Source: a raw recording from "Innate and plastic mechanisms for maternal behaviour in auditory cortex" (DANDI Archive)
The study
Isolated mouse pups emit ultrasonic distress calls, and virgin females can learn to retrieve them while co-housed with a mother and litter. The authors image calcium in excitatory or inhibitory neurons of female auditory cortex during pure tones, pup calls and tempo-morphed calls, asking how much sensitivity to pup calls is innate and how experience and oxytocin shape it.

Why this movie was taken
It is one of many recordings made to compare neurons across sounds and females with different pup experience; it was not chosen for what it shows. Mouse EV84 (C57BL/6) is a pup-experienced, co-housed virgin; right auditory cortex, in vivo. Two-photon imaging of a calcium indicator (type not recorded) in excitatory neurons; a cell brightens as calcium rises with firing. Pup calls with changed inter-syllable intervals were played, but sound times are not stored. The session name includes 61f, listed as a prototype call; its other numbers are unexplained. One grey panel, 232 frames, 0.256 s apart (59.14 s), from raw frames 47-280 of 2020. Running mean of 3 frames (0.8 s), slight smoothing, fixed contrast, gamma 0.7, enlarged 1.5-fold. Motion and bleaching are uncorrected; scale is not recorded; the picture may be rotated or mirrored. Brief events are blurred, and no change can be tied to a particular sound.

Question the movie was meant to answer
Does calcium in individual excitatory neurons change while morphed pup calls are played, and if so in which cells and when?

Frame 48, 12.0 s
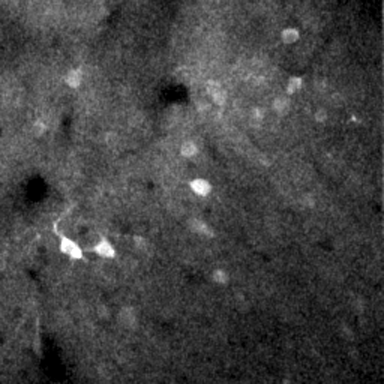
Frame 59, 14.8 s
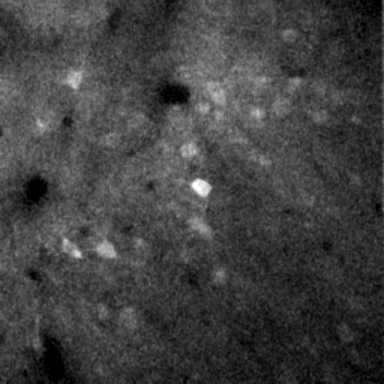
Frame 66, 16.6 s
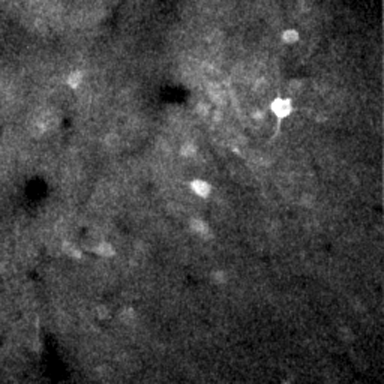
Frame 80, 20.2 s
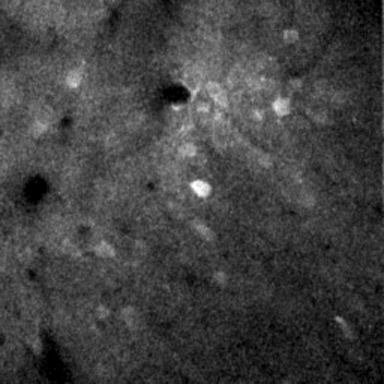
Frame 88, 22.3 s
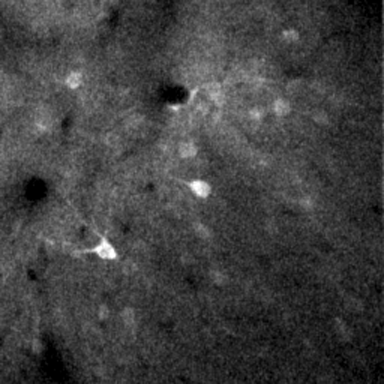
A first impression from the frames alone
One tiny process is among the most repeatedly active elements in the field. Frames: a spot, sometimes a short line, appears at what looks like the same tissue position at 11.8-13.3, 18.4, 25.3-25.9, 38.7-39.7, 42.2-43.8 and 47.1-48.9 s, and is weak or absent in many sampled frames between. That is about six episodes, more than any soma shows clearly, yet the notes mention it only in passing. No nearby soma lights consistently with it. Inference: it may be a bouton or axon segment of an unseen, frequently firing cell, or a dendritic hot spot. A repeatedly driven input could track the sound sequence better than the sparse somata.

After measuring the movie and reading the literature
One tiny nerve process lights up six times
A tiny nerve-cell process in one mouse's auditory cortex lit up six times at one fixed spot during a one-minute clip, more often than nearly all other structures in view, but only once strongly in a clip from a second recording of the same field; it is probably part of a nerve cell whose body is out of view, and whether sound drove it could not be tested.

What cannot be said comes first: no sound times are stored, so nothing here tests whether pup calls drove this process. Nor can an axon be told from a dendrite without depth, scale or tracing.

The observation itself holds. A compact element near the right edge gives six transients in one 59 s clip, peaking at 13.1, 17.9, 25.6, 38.1, 42.8 and 47.4 s, with dF/F of 1.6-2.6. Quiet control regions gave one comparable peak in 200. Its brightest pixel returns to within 1-2 px in all six, and static somata and vessels do not covary with it.

It is first of 60 active elements at four relative thresholds. The lead is narrow: a looped process has five events and one soma four or five, and with a fixed threshold that soma also reaches six. So it is among the most repeatedly active elements, not clearly above every soma. No regular interval was found (p = 0.90), but six events are too few to exclude one.

A second recording of the same field shows the same spot with one large event and two minor ones. The structure is stable; the high rate is not reproduced. A slightly different focal plane could contribute, because the local match near the spot is 0.90 against 0.98 elsewhere. Compact elements with five or more events occur in three of five other movies.

Could the processing have made it? The running mean widens each event and merges close ones, and cannot create six separate rises. Fixed gamma and contrast were undone. Excerpting matters more: 234 of 2020 raw frames cannot give a typical rate, and the comparison clip is also short. A single optical plane hides connections above and below.

What is it? None of 16 large elements follows it. A dim patch at the right edge, where the tail points, covaries beyond comparison patches in both recordings. That favours a segment of an out-of-focus neuron, at about 70%. The link is incomplete: one patch point rises with four of six and three of three spot events, the other with three of six and one of three, and the point between them is weaker. A local dendritic event or an unrelated bouton remains possible.

The source paper could not be read. The nearest opened work already describes calcium transients in thin auditory-cortical dendrites, sometimes confined to one branch (PMC9233502). What is left is one unlabelled example, with an ordinary likely explanation.

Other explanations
(a) Local dendritic or synaptic hot spot without firing of the parent cell: about 12%. For: compact, no in-focus soma matches. Against: covarying edge patch; a hidden soma suffices. Needs branch tracing; cannot be run.
(b) Axon bouton with an unrelated edge patch: about 12%. For: half-maximum area about 14 px, patch agreement incomplete. Against: tail and arm look like a continuous process. Needs structural label; cannot be run.
(c) Sound-locked input tracking the calls (could accompany any of these): untestable, about 10%. Against: no regular interval found; one large event in the other morphed-call clip, whose sounds may differ.
(d) Axial motion or focus: under 3% for the six events; static features do not covary. But a small focus difference BETWEEN recordings could explain the lower rate in rec_15980620: local map match near the spot is 0.90 against 0.98 on the left, though spot baseline is similar (841 and 806).
(e) Different structures at one place: under 5%.
(f) Noise, saturation or display: made very unlikely by control regions.

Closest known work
PMC9233502 (opened, passages), the nearest: two-photon calcium imaging of tuft and basal dendrites of layer 2/3 pyramidal cells in mouse auditory cortex. Same: calcium transients in thin processes, occasionally confined to one branch. Differs: anaesthetised, tones, some dendrites traced to their soma, known sound times.
PMC5614559 (opened, passages): calcium transients of single thalamocortical boutons in auditory cortex, with differently tuned neighbours. Differs: indicator in thalamic axons only, anaesthetised, tones.
PMC6974354 (opened, passages): layer 5 tuft transients largely shared with trunk and soma. Differs: visual cortex, traced cells.
PMC6664352 (opened, passages): review; one compartment's signal is hard to interpret alone.
Left as new: only this one unlabelled example.

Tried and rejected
Focus or axial motion within the clip; regular timing; noise. A first event count with a low threshold gave noisy peaks on constantly bright cells (e.g. 12 at 205,196) and was not used. Four hand-placed soma traces in a check missed the somata and were not used. Two small companions (323,84 and 359,86; r about 0.6, just above the largest time-shifted maximum of 0.59) were weak or absent in the second recording (p 0.04 and 0.34) and set aside, as was (214,60) (r 0.51, then -0.19). A check returned nothing and was rerun as a check. Sound alignment was impossible.

